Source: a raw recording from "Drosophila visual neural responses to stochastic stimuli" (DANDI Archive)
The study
The authors alter ion channel expression in single cell types of the fly's motion-detection circuit and image neurons during visual stimulation, to ask how input timing relates to the speed tuning of the direction-selective T4 (light-edge) and T5 (dark-edge) cells.

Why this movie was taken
It is one recording of many, not chosen for what it shows. By its label (T4T5_GC6f_CacRNAi) this living female fly is a genetic control: a cac RNAi transgene with no target cell type. Two-photon imaging (930 nm) of the optic lobe; T4 and T5 carry GCaMP6f, which brightens as calcium rises. Left: fluorescence, fixed contrast. Right: dF/F against each pixel's 25th percentile in this clip, from -37.1% (black) to +646.1% (white), dim pixels damped. The clip covers 0 to 59.69 s in 195 frames, about 0.31 s apart, each averaging 4 raw frames, so faster changes are blurred. It is only raw frames 1-780 of 12762. Times assume 13 Hz; the series header says 3 Hz, taken to be an error. Smoothed by 1 px, enlarged 2x; scale not recorded; view may be rotated or mirrored. Stored frames appear already motion-corrected, so black margins and jumps can occur; bleaching is uncorrected. Stimulus content and times are not stored; horizontal stripes or uniform flicker are probably stray stimulus light.

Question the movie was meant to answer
Does calcium in T4 and T5 neurons of this control fly change during the session, and if so where and when?

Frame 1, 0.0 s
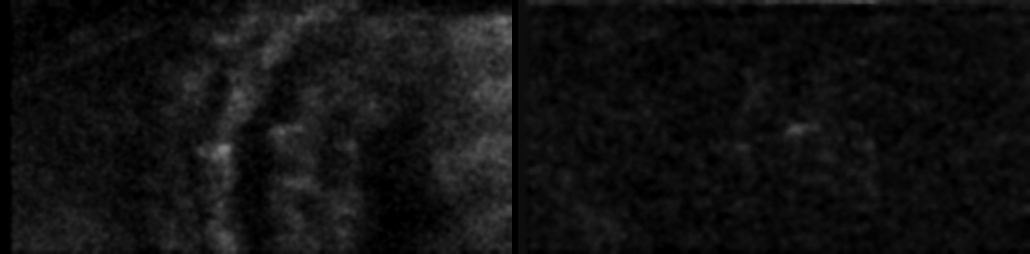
T4 and T5 are the first strongly direction-selective neurons in the fly's motion pathway. From other work, T4 dendrites in the medulla compare light-edge inputs from neighbouring points in visual space, and T5 dendrites in the lobula do the same for dark edges. Differences in input timing make one direction effective, and each subtype sends its axon to one of four lobula plate layers, each layer serving one direction. Depolarisation admits calcium, which GCaMP6f reports with a lag. Cacophony is the pore-forming subunit of a presynaptic voltage-gated calcium channel, but with no driver for the RNAi, these circuits should be essentially normal, providing the reference for timing and speed tuning.

The labelled neuropil forms roughly parallel bands separated by dark gaps, with diffuse signal beyond the last gap. The bands are probably terminal or dendritic layers, and the diffuse region possibly cell bodies, though this view cannot settle it.

Most of the population is now near its low-calcium reference. One small patch in a central band is moderately raised, with a fainter rise in the neighbouring band, suggesting that a few columns' processes are active. Local visual drive or spontaneous activity could explain this; a single frame cannot distinguish them.

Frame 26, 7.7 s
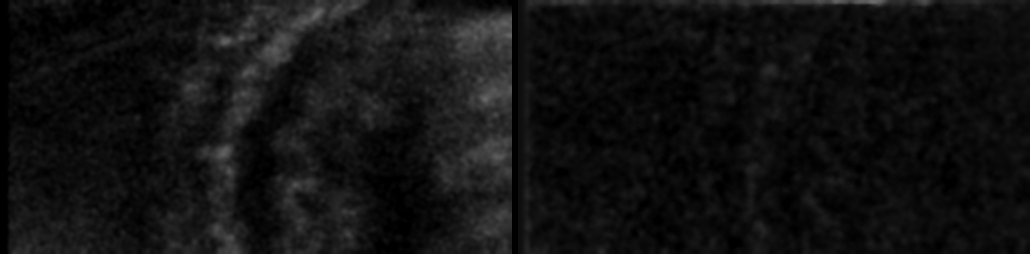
Small groups of T4/T5 processes fire brief calcium transients at different times, while most of the population stays near its reference. The patch raised at the start has faded by 1.2 s. At 3.7 s a short stretch of the outermost band, the one farthest from the probable cell bodies, brightens strongly. It has dimmed by 5.2 s, when a separate stretch of the neighbouring band rises. Both are raised at 6.5 s, the outer one for a second time, and both are close to baseline by 7.7 s.

The rise and fall within a second or two fits calcium entering during short depolarisations and then being cleared, with GCaMP6f slowing the apparent decay. Because the surrounding bands change little, tissue movement is an unlikely cause of the main transients. If these bands are lobula plate layers, the separate timing would suit subtypes tuned to different directions, each driven by local motion. Without stimulus times, spontaneous activity remains possible.

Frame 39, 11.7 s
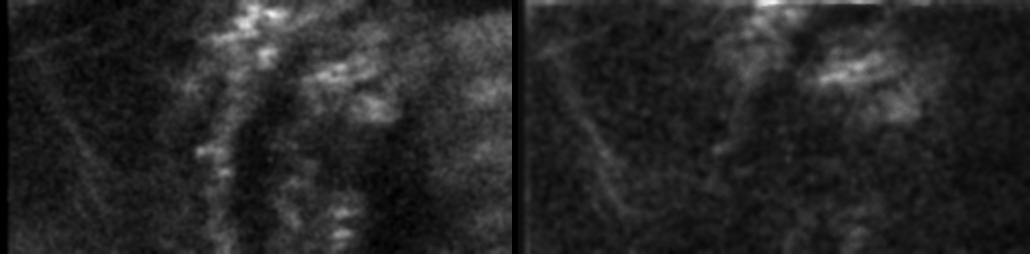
After about three quiet seconds, T4/T5 calcium rises in several places at once, probably because a visual stimulus reaches these columns. Through 10.5 s the population shows only faint flickers. From about 9 s, however, a glow builds across the whole field, including the unlabelled gaps; it is probably stray light from a brightening display, and it inflates weak dF/F. At 10.8 s small foci appear at the curved end of the bands and across the dark gap. By 11.1 s that end of the outer bands is intensely active, with processes across the gap and a small row of spots farther along that inner region. By 11.7 s the outer focus has dimmed and its raised area extends along the bands, while the inner processes form elongated strands.

A light edge entering the visual field would drive T4 cells in this way. Two other recordings of this no-driver genotype also burst between 11 and 12 s, so stimulus drive is more likely than a spontaneous burst. The brain shifts slightly and thin fibres outside the bands come and go, so movement may contribute to the fainter changes, but not to the intense foci.

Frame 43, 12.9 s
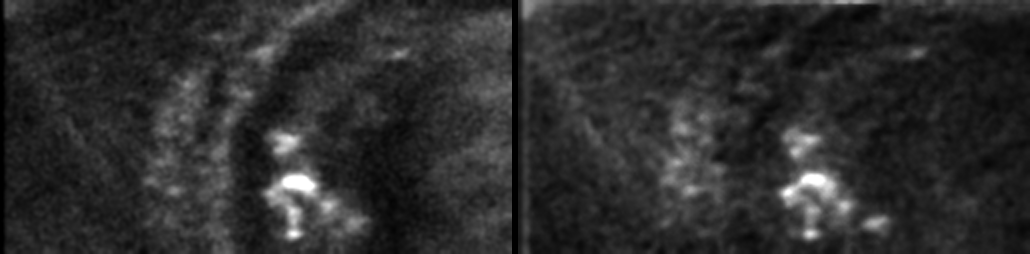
T4/T5 calcium activity advances along the labelled layers on both sides of the dark gap, away from the curved end where it began at 11.1 s. In the outermost band, a compact focus appears at 12.0 s, peaks at 12.3 s, then spreads and weakens farther along by 12.9 s. Across the gap, the elongated strands fade as a spot at their near end brightens at 12.3 s, and by 12.9 s a branched cluster farther along is intensely bright. The main band between these regions rises only weakly.

Neighbouring columns represent neighbouring points in visual space, so a moving edge would recruit them in this order. The stray glow is still building, so it is probably a light edge, the kind T4 detects. In other work, each lobula plate layer carries one direction and adjacent layers carry opposite ones (PMC7069908); if these bands are such layers, the outermost prefers this direction and the main band does not. Two other recordings of this genotype show the same advance at the same time, which argues against a spontaneous wave. The image blurs at 12.6 s and a thin fibre fades, but slight movement cannot readily produce an ordered advance.

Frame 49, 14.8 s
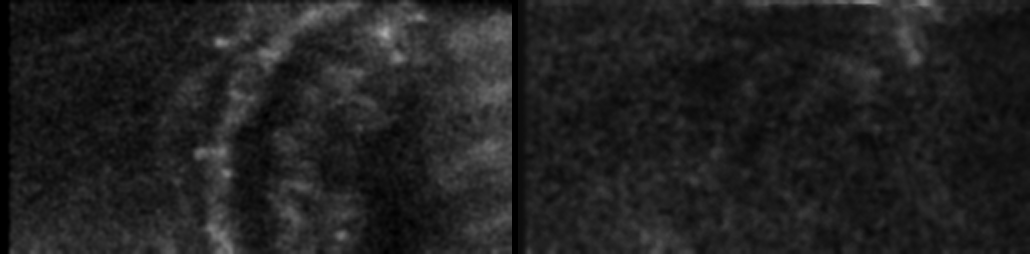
The burst ends and T4/T5 processes clear their calcium within about a second. Across the dark gap, the branched cluster keeps its outline as it dims from 12.9 to 13.8 s, and it is near its reference by 14.2 s. Similar strands remain faintly visible there, so much of the fading is probably real calcium removal by pumps and exchangers, slowed in appearance by GCaMP6f unbinding, rather than tissue leaving the plane. This strengthens the earlier case for calcium entry in that cluster. Its smaller neighbour, nearer the end where activity began, fades first, as expected if recruitment advanced in that direction.

In the outer bands, the spread signal condenses into a focus at 13.2 s, then subsides. The second outer band becomes faint while the main band sharpens, so the brain is probably still shifting. A patch near the starting end stays modestly raised at 14.8 s; lying near the frame's edge, it could be either new activity or movement.

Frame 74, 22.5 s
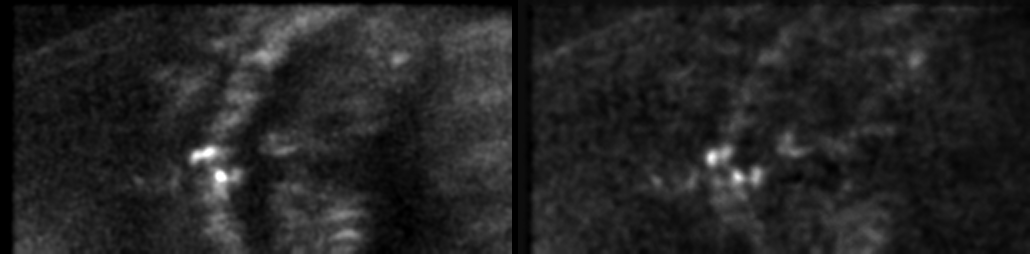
After a quiet interval, weak T4/T5 activity returns about every two seconds, and then a few processes fire strongly. The edge patch left at 14.8 s has faded by 17.2 s, yet the glow in the unlabelled gaps stays high, so the display probably remains bright. Around 18.2 s many spots along the outer bands and across the dark gap brighten modestly together. They do so again around 20.3 s, when the strongest is a short outer process near the curved end. That rise has subsided by 21.2 s, and a third, mainly in the outer bands, follows near 21.8 s.

At 22.5 s two compact foci midway along the main band are intensely bright, with weaker strands opposite them across the gap. One focus matches a small process already visible at 14.8 s, favouring calcium entry over new tissue entering the plane. Local motion in a few columns could cause this, though spontaneous activity remains possible. The repeated earlier rises are simultaneous rather than advancing, surrounding tissue changes outline with them, and two other recordings of this genotype show no clear counterpart. They may therefore reflect brain movement or this fly's own state more than the stimulus.

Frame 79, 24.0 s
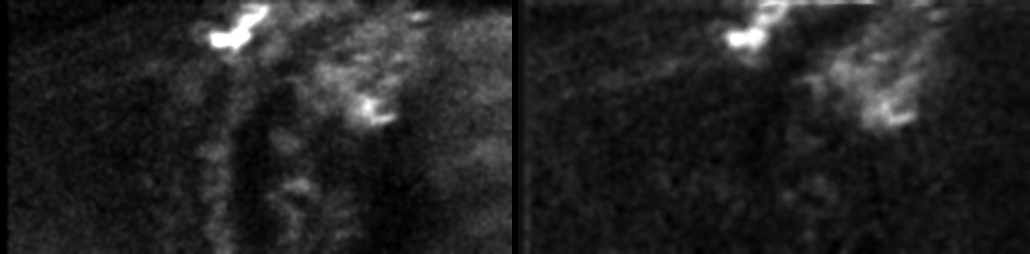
T4/T5 calcium activity now sweeps through the labelled neuropil, recruiting far more processes than the local transients before it. The two foci in the main band fade between 22.8 and 23.7 s as their calcium is cleared. At 23.1 s a dense group of processes across the dark gap brightens at the frame's edge. Over the next second its leading border advances inward, away from the curved end as in the 11-13 s burst, while the part that lit first dims by 24.0 s. The outer band joins later, faintly at 23.4 s and intensely at its edge end by 24.0 s.

The stray glow, high since 13 s, has been falling since about 22 s, so the display is probably darkening. A dark edge moving the same way as the earlier light edge would explain a sweep along the same route, now driven by T5. Two other recordings of this genotype show a sweep in this direction from about 24 s, making a spontaneous wave unlikely. The gap and the rest of the main band stay roughly in place, so sliding tissue cannot easily explain the advance. The delay of at least 0.3 s between regions is long for conduction within one neuron, so they probably represent different visual positions or contain differently tuned subtypes.

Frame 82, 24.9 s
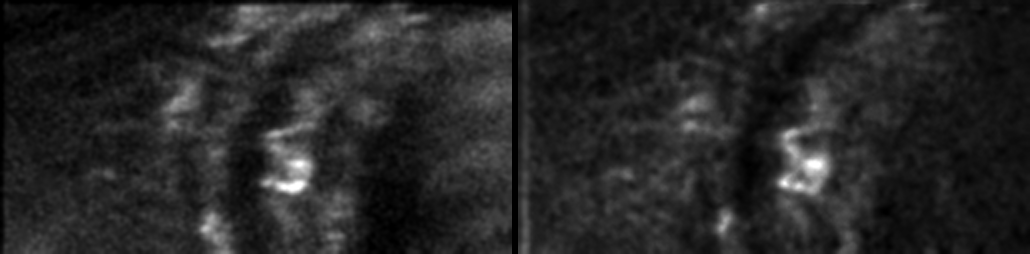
The calcium sweep continues along the layers on both sides of the dark gap, with T4/T5 processes firing in sequence. Across the gap, the broad group that led at 24.0 s dims as a strand beside the gap brightens at 24.3 s. A hooked strand farther along follows at 24.6 s, and by 24.9 s a compact, intensely bright cluster lies beyond it. The last two sit where small processes were already visible at 24.0 s, favouring calcium entry over new tissue entering the plane. The earlier members are still fading, consistent with calcium clearance and slow GCaMP6f decay.

The outermost band follows the same course more weakly: its edge focus fades by 24.6 s as a patch farther along rises, so its activity also moves away from the curved end. Such parallel recruitment is expected if one moving edge crosses matching columns in both regions. The main band stays mostly quiet, as it did during the 11-13 s burst, apart from a spot at its far end. That spot could belong to a differently tuned subtype or answer a separate local stimulus. Slight movement may add to the fainter changes.

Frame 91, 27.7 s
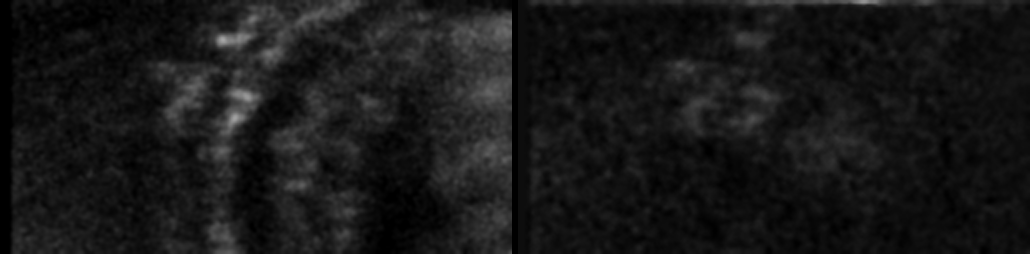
The T4/T5 sweep peaks, reaches the far end of the visible layers across the dark gap, and then ends as the cells clear their calcium. At 25.2 s the compact cluster brightens further, and strands farther along join it. So does a row of short, parallel processes in a layer deeper from the gap, which probably belong to other columns or to a different cell type or subtype. All have dimmed sharply by 25.8 s, and only a weak, diffuse rise is left by 26.8 s. Faint strands still occupy the same layers at 27.7 s, so calcium removal and slow GCaMP6f unbinding probably explain most of the loss.

The outer bands do not simply fall silent. Main-band processes midway along rise moderately at 25.5 s. A second rise follows near the curved end at 26.2 s and in the middle of both outer bands at about 26.8 s, still faintly present at 27.7 s. It shows no clear advance, and fibres appear and vanish beside it as the band changes outline, so movement probably contributes. The stray glow sinks to its floor by about 27 s, consistent with a display that has finished darkening and with a dark edge having left this part of visual space.

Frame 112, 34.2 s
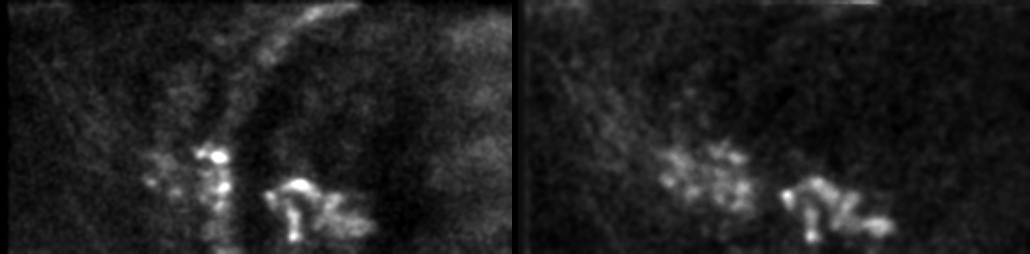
T4/T5 processes clear the last calcium of the earlier sweep, rest for about three seconds, then enter another strong burst. From 29.8 to 32.0 s the bands keep their outline, dF/F is nearly flat and the stray glow is at its floor, so this is a real low-calcium state in a fairly still brain. At 32.3 s, within one frame, a patch of the outermost band becomes strongly active and the curved end of the main band brightens. The patch peaks near 32.9 s, subsides while weak activity extends along the band, and is faint by 33.8 s. At 34.2 s clustered spots farther along both outer bands are bright, with an intensely active, hooked group of processes at a similar level across the gap.

The glow begins to rise again near 33.2 s, so the display is probably brightening and a light edge would be driving T4. Two other recordings of this genotype show an outermost-band patch from about 32 s and the larger burst near 34 s, so both are probably stimulus-driven. Activation at matched positions would suit retinotopic columns seeing the same edge. Fainter fibres outside the bands suggest slight movement, but the confined clusters favour calcium entry.

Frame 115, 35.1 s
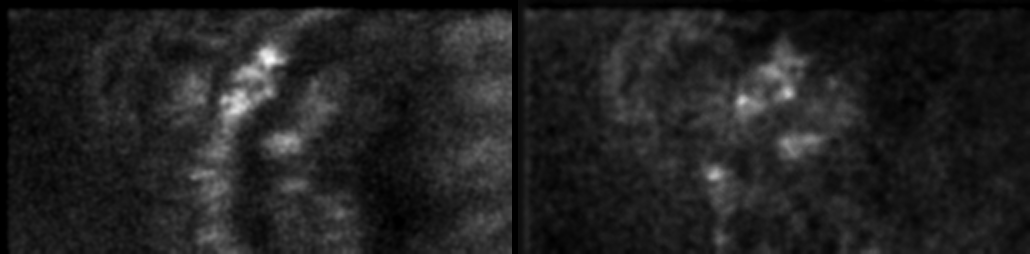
T4/T5 recruitment advances along the layers on both sides of the dark gap toward the curved end of the main band, opposite to the 11-13 and 23-25 s sweeps. In the main band, two small spots appear beyond the bright cluster at 34.5 s, one process there becomes intensely active at 34.8 s, and by 35.1 s an elongated cluster farther along is bright. Across the gap, the hooked group fades as a spot farther along grows into a compact patch that is still raised at 35.1 s, with a weak, diffuse rise beyond it. The outermost band's cluster has faded by 34.8 s.

The layers have exchanged roles: the main band, weak in the two earlier sweeps, now leads, while the outermost band drops out. This is what neighbouring lobula plate layers with opposite preferred directions would do, as shown in other work (PMC7069908). The region across the gap follows both directions, so it probably holds dendrites or terminals of several subtypes. Two other recordings of this genotype reverse direction at the same time, which favours a reversed stimulus over a spontaneous wave. One main-band spot stays raised behind the front, so calcium entry or clearance probably differs among processes.

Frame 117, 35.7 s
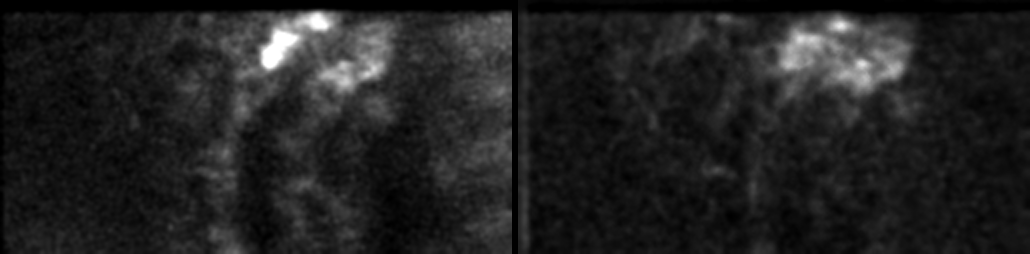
The T4/T5 sweep reaches the curved end of the main band and grows on both sides of the dark gap. In the main band, calcium concentrates into an intense cluster ahead of the earlier spots at 35.4 s. By 35.7 s that cluster remains bright and a second focus lies farther along, at the frame's edge. The spot left behind the front at 35.1 s has nearly faded, so its calcium was also cleared, only later. Across the gap, the compact patch dims by 35.4 s as two weak groups rise beyond it, and these become a broad, brightly active cluster by 35.7 s.

The parallel advance continues, as expected if a moving edge recruits matching columns in both regions. The gap's upper part also brightens, perhaps from active processes crossing it, out-of-focus light or slight movement. The lower bands stay nearly in place, so movement is unlikely to explain the main rise.

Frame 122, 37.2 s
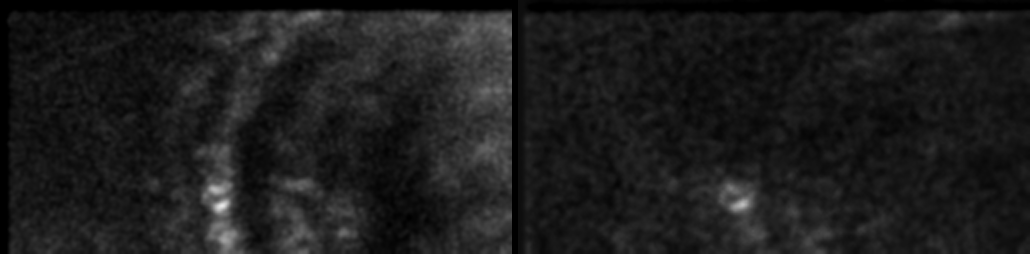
The T4/T5 sweep peaks at the curved end, runs out there, and the cells clear their calcium within about a second. The main-band cluster that led at 35.7 s fades first, leaving an edge focus that dims by 36.6 s. Across the gap, the broad cluster strengthens on its far side at 36.0 s, then dims within much the same rounded outline. That favours calcium removal, slowed in appearance by GCaMP6f unbinding, over tissue leaving the plane. A spot farther along the edge rises at 36.6 s and is nearly gone by 37.2 s, the last sign of the advance.

By 37.2 s a new compact pair of foci is active in the main band, well behind where the sweep ended, with only faint signal opposite. The process was already visible at 36.9 s, so this is probably fresh calcium entry in one or a few columns, either local visual drive or spontaneous. The outer band becomes slightly clearer, so small movement continues.

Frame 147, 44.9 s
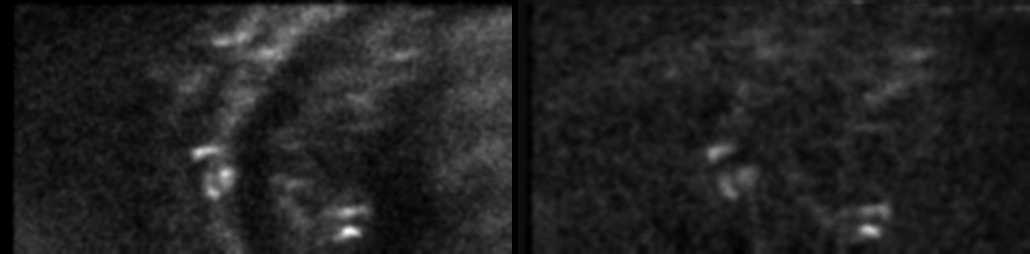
The T4/T5 population shifts from sweeping bursts to local activity that returns to many of the same processes. The main-band pair that became active at 37.2 s stays strongly raised for over two seconds, peaks at 39.1 s and is nearly back to reference by 40.3 s. That is longer than the earlier one-second decays, so calcium probably kept entering or entered repeatedly. Nearby main-band foci and two short parallel strands deeper across the gap then fire three times, near 41.0, 42.8 and 44.9 s, falling back in between. The 42.8 s event is the strongest in the main band and matches the last in the deeper strands. At 44.9 s a short process just outside the main band is also active, and weak strands rise farther along the inner region.

The same processes remain dimly visible between events, favouring renewed calcium entry over new tissue arriving. The brain shifts sideways at the same rhythm of about two seconds, however, so movement may exaggerate the rises, and the fly's own movements could accompany them. Two other recordings of this genotype show no clear counterpart to the three later events, so they are probably not locked to the stimulus. The stray glow stays high throughout, so the display is probably still bright.

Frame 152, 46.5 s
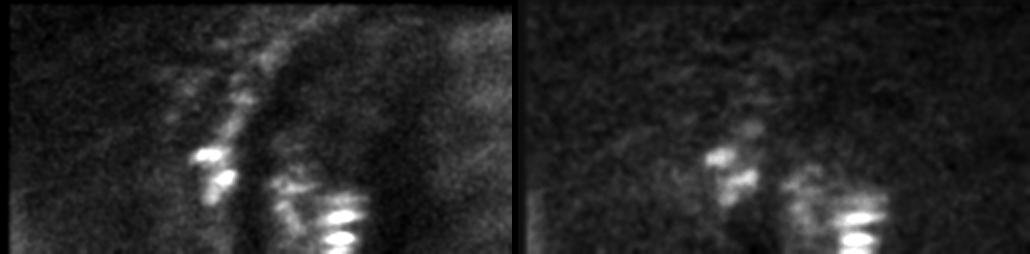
The same small set of T4/T5 processes clears its calcium, pauses for a fraction of a second, then fires again much more strongly and with more neighbours. One main-band focus brightens further at 45.2 s while the deeper strands dim, and by 45.5 s nearly all are close to reference. At 45.8 s a weak rise appears in the adjoining stretch of main band, with a faint row of spots opposite. It extends toward the earlier pair by 46.2 s, as the deeper strands reactivate. By 46.5 s the pair, the process beside it and the deeper strands are intensely active, joined by branched processes across the gap.

This order would suit a moving edge reaching these columns, and two other recordings of this genotype also begin a burst in the same part of the layers at about 46.3 s, so stimulus drive is likely. The deeper strands were also strongly active at 25.2 s, late in the previous darkening of the display, so they may favour dark edges. The fall by 45.5 s is quick for GCaMP6f, and the bands shift slightly, so movement may have exaggerated it. It cannot readily explain the final surge, because the same processes were dimly visible beforehand and the rest of the band stays comparatively quiet.

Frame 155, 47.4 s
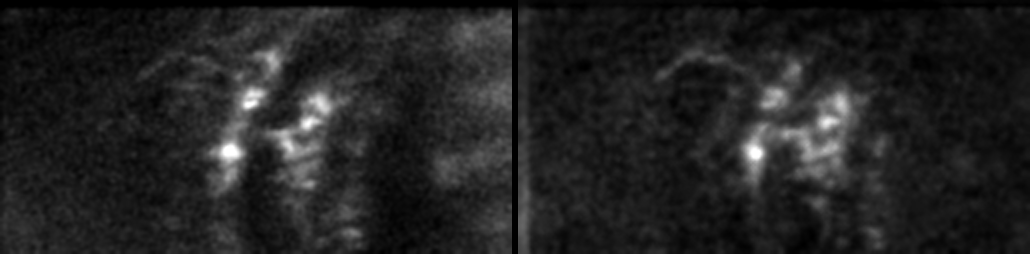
T4/T5 activity now sweeps from the firing group toward the curved end of the main band, on both sides of the dark gap, the same direction as the 34-36 s burst. The deeper strands lead the decline: they dim at 46.8 s and are much weaker by 47.1 s. Across the gap, a branched cluster brightens at 46.8 s, a hooked process farther along peaks at 47.1 s, and two foci beyond it are bright by 47.4 s, while the hook fades. The main band recruits new foci ahead at 47.4 s, yet one process behind them stays intensely active, so calcium entry probably continues there. The outermost band stays nearly silent.

Main-band recruitment without the outermost band again fits two layers with opposite preferred directions, here driven toward the curved end. The stray glow starts to fall by 47.4 s, so this is probably a dark edge, which drives T5, retracing the route of the earlier light edge. Two other recordings of this genotype sweep the same way over the same seconds, so a spontaneous wave is unlikely. A thin fibre outside the band appears abruptly at 47.4 s; it could be an active neurite, but the diffuse region also changes outline, so movement into focus is as likely.

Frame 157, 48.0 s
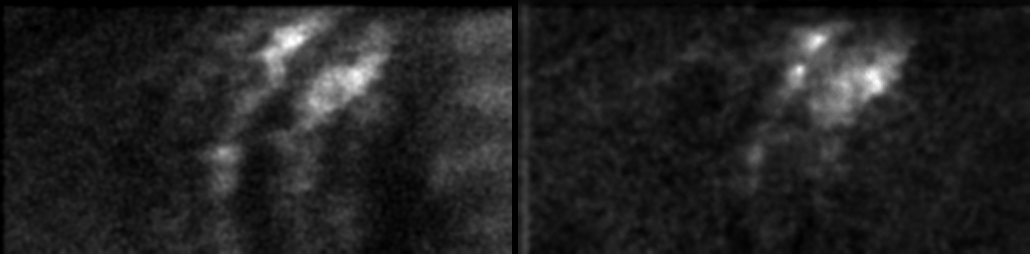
The T4/T5 sweep reaches the curved end of the main band on both sides of the dark gap, while processes behind it clear their calcium. Across the gap, the branched group sinks to a weak haze by 47.7 s as a compact cluster ahead becomes intense; by 48.0 s activity fills a broad patch farther along, strongest on its far side. In the main band, a focus ahead brightens at 47.7 s, joined by another nearer the end at 48.0 s.

Across the gap, route and pace match the 34-36 s burst closely, as expected if similar motion recruits the same retinotopic columns; the main-band front is somewhat slower this time. The process still firing behind the front at 47.4 s loses most of its dF/F, but it also shifts slightly sideways, so movement probably exaggerates this calcium loss. The thin outer fibre persists at 47.7 s, then nearly vanishes as fine detail blurs, leaving its activity unresolved.

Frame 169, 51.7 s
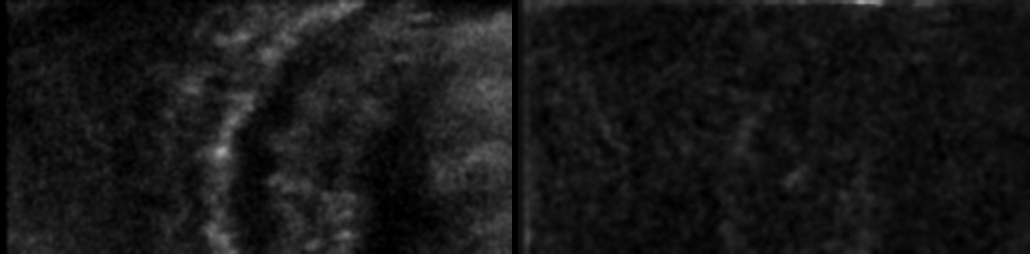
The T4/T5 sweep leaves through the curved end at the frame's edge, and the population then clears its calcium and returns close to its low state. At 48.6 s processes on both sides of the dark gap are intensely active at that edge, beyond the patch that led at 48.0 s, which is already dimming. Most of this has gone by 49.2 s. One inner focus brightens again at 49.8 s, is still raised at 50.5 s and almost gone by 51.1 s; longer or repeated calcium entry would explain this, but shifting black margins make dF/F at the edge unreliable.

A weak rise then runs along a long stretch of main band from 49.8 to 51.1 s without advancing. Thin fibres outside the band appear and are replaced by others meanwhile, so movement through focus is at least as likely as weak calcium entry. The stray glow sinks to its floor by about 51 s, as expected if the display has finished darkening. By 51.7 s the bands remain traceable while dF/F is nearly flat, apart from a faint spot across the gap, so the quiet is probably real.

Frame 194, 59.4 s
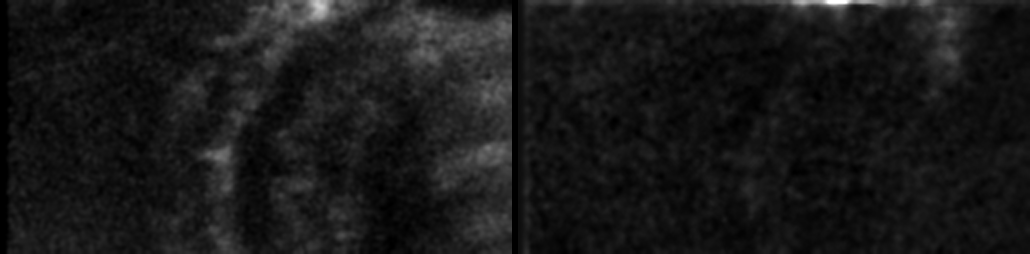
T4/T5 processes stay quiet for about six seconds, and calcium begins to rise locally at the very end. From 52.9 to 56.9 s dF/F is nearly flat along the bands and across the dark gap, and the stray glow is at its floor, although fine detail softens there and slow drift through focus probably continues. At 58.2 s a small main-band process and a few spots opposite rise only weakly.

From about 57.8 s the glow builds again in the unlabelled gaps, so the display is probably brightening once more; this lifts weak dF/F everywhere. By 59.4 s the main band is bright at its curved end, and a patch near the border of the diffuse region, well across the gap, is moderately raised. The band focus is bright in fluorescence itself, favouring calcium entry. The whole arrangement resembles 10.8 s, just before the first burst, and comes a similar time after the glow began, so the stimulus sequence is probably starting over and a new burst is likely. Edge artefacts and slight changes in tissue outline still limit confidence in the weaker patch.

